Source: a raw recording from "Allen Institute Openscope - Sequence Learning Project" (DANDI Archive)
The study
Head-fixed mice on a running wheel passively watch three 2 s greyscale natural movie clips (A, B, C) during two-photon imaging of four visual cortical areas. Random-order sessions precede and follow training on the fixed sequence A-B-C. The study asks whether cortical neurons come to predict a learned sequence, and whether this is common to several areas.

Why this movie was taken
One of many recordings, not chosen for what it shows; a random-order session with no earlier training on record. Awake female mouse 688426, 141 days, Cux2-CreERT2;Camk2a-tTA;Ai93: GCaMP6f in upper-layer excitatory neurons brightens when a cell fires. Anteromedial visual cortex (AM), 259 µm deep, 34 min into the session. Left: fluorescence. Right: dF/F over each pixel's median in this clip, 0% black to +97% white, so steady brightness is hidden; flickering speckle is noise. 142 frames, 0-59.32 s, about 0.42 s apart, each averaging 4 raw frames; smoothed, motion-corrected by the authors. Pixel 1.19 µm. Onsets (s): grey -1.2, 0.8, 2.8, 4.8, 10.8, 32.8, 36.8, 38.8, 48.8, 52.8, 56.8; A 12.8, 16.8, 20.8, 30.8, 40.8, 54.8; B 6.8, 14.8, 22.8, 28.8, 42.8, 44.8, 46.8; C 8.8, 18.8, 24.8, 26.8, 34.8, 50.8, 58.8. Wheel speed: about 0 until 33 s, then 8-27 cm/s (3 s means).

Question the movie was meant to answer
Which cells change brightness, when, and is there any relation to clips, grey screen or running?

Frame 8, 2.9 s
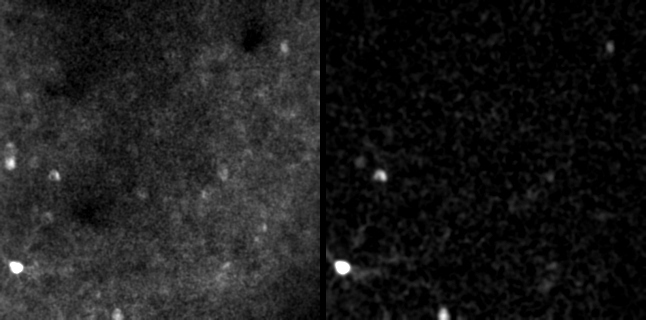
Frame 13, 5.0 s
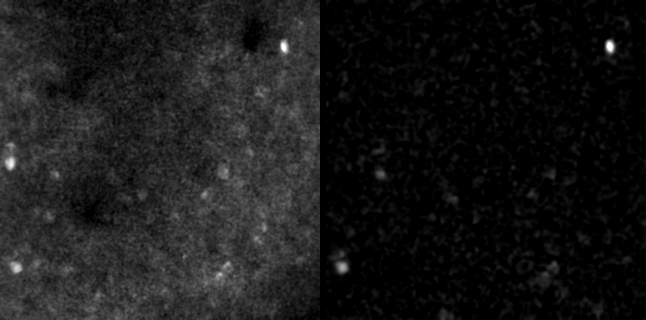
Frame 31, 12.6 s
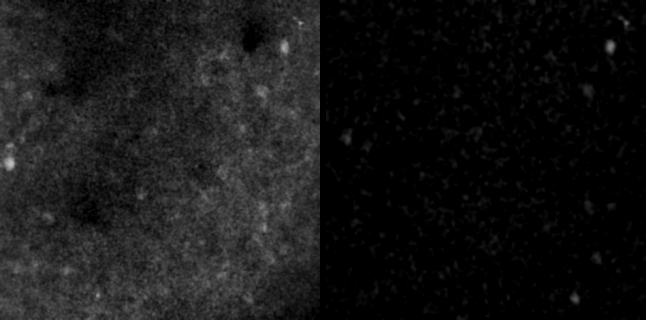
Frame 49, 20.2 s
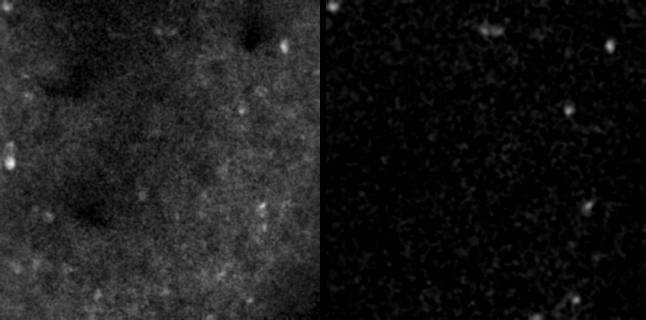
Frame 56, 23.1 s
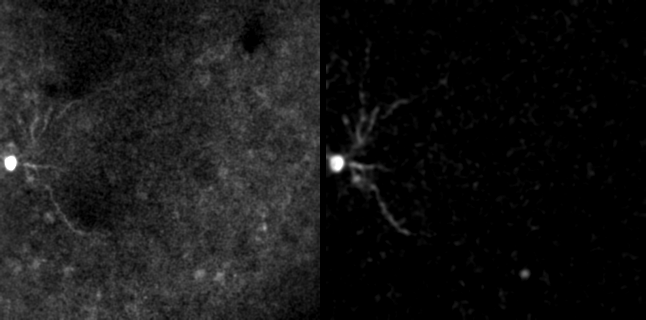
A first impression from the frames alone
The most often active neuron at rest falls silent at about 29 s, before running starts, and is not seen firing again. Seen: the upper-right soma brightens in many separate episodes in grey, A, B and C between about 2.5 and 29.0 s (5.0, 8.4, 11.8, 15.1, 20.2, 25.2-29.0 s). It is absent from dF/F in almost every sheet frame from 29.9 s to the end. A right-side soma active at 16.8-20.2 and 29.9-30.3 s is likewise not clearly active later. The notes follow these cells at rest but never point out that they disappear. Inference: running or the arousal before it may suppress a subset of AM cells, in line with the published lower average AM activity during running cited in the notes. The silence starts several seconds before the wheel moves, so an internal state change, slow drift of ensemble membership or a small axial shift are also possible.

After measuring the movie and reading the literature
Busiest resting brain cell goes quiet, unexplained
One nerve cell in a mouse's visual cortex was active for almost half a minute while the mouse sat still, then went quiet a few seconds before the mouse ran and showed no clear activity for the rest of the minute; the cell was still in view, but with only one such stop recorded the cause cannot be told.

The cause of this silence cannot be tested here: there is one cell, one stop and one run, with no pupil or body video and wheel speed only in 3-s means.

What is seen is solid. Of 61 detected ROIs in this anteromedial field, one soma in the upper right was the busiest, with 11-12 calcium rises between 2.5 and 28.2 s. It was back to baseline by about 30 s and showed no clear event for the remaining 29 s. Events injected into its silent trace were found in 89% of trials at +20% and always at +30%, so only weak firing could have been missed. The cell did not leave the plane: its resting brightness and shape match those in earlier pauses, shifts are at most 0.2 px and neighbours are unchanged. Averaging four frames cannot make such a silence. The clips do not explain it either. The second soma in the first report only fades, with a small rise near 45.9 s.

The evidence on running is split. For suppression, this cell has the largest rest-minus-run difference of the 61; corrected for choosing it, one-sided p is 0.014-0.042 and two-sided 0.028-0.113, depending on the window. A long-active V1 cell in the same mouse was silent during a run and active only afterwards. Population similarity is also lowest near 27 s.

Against it, the two other cells with such long epochs, in two other movies, stopped with no run, one of them in a mouse that hardly moved. Field-wide event rate did not fall. Seven days later a soma within about 2 px of the expected place, probably the same cell, had three large events: one at rest, one in an 8 cm/s bin and one just before a run. It was silent in the fastest bins, but 44% of time shifts give that by chance. In the LM movie that goes from rest to running, 0 of 5 cells were confined to rest.

I narrowly prefer slow irregular fluctuation of this cell (50%) over arousal or movement suppression (43%). The nearest paper opened, PMC8967903, already reports running- and pupil-suppressed cells in AM; PMC9512619 reports cells depressed after fidgets. What is left as new is a single cell's early stop, of unknown cause. Whole-session traces of this ROI aligned to many run onsets and pupil size would decide.

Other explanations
1. Suppression by arousal or small movement before and during running (about 43%). For: the three 'against' items above; silence throughout 33-59 s of running; known AM suppression (PMC8967903) and fidget-depressed cells (PMC9512619); 0 of 21 frames active in the fastest bins (16 cm/s or more) for the matched soma a week later, though 44% of circular shifts give the same. 21 of 35 ROIs with at least 3 events are confined to one side of the transition in this movie, against 15 of 41 in the all-rest movie, Fisher p 0.065. Against: one transition; quiet by about 30 s, 3-6 s before the run bin; the matched soma has a 1.08 peak in the 8 cm/s bin and a 1.21 peak in the 3 cm/s bin before the next run, and its mean dF/F is slightly higher at 3 cm/s or more (0.134) than at 1 or less (0.110). Rest-to-run in LM (rec_16014924): 0 of 5 cells with at least 3 events were confined to rest.
2. Axial shift, motion or bleaching (about 2%): against, unchanged resting brightness and shape, small shifts, stable neighbours.
3. Stimulus (about 2%): against, it fired in grey, A, B and C before 29 s and in none after about 30 s.
4. Competition from the bright left-edge neuron bursting at 23.1 and 29.0 s, near both silences (about 2%): against, the decline starts first both times (21.5 and 28.6 s); only 2 coincidences.
5. Epileptiform event (under 1%): 1/7 Cux2;Camk2a;Ai93 mice in PMC5604087; mean brightness near 29 s rises only about 2%.

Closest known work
Nearest: PMC8967903 (passages read). Allen data including Cux2 layer 2/3 and AM; every area has cells negatively correlated with running, AM is net negative when stimuli are shown, and pupil gives almost identical results. Same: area, line, direction. Differs: session-long correlations. Left as new: one cell going quiet seconds before one run, cause untested.
PMC9512619 (passages read): 21.3% of neurons 'depressed' after fidgets, Ai93 lines including Cux2. Differs: AM not studied; averages of many fidgets.
PMC8397750 (passages read): V1 natural-movie responses are episodic with gain changing over weeks. Differs: movie-locked; this cell is not.
PMC5604087 (passages read): epileptiform events in Ai93 lines. Differs: large, field-wide.
PMC8376248 (abstract only): fewer than half of cells stay active across sessions. PMC11076042 (abstract only): model of slow excitability drift. Both concern longer times.

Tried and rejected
- Events hidden in unsampled frames: rejected, all 142 traced; limit about +20%.
- Focus loss, drift, bleaching: rejected.
- Projection and processing: the 4-frame averaging and smoothing can hide weak events but cannot create a 29 s silence. The left panel was used, so the dF/F median is not involved. 4.2% of soma pixels saturate before 30 s (peaks slightly underestimated), none touch the floor afterwards. The excerpt is the main limit: 59 s of a session of over an hour decides what counts as 'never again'.
- General suppression by running: events per min per ROI, running against rest: 3.24/3.16 here, 3.86/2.80, 3.89/2.15 and 4.29/2.88 in three others; mean dF/F here 0.059/0.071, affected by two bright cells.
- Excess of rest-only cells: 13 early-only and 8 late-only of 35 here; 12 and 3 of 41 in the all-rest movie; 12 and 3 of 26 in the V1 movie.
- Same cell a week later: offset agrees to about 2 px, local correlation 0.69-0.81; chance of an active ROI within 2.5 px is 0.8%. Probable, not proven.
- The first version called the p values uncorrected and omitted the V1 cell's silence during its run; both are now given.
- Limits: ROIs are discs, and one bright cell can give 2-3 ROIs.

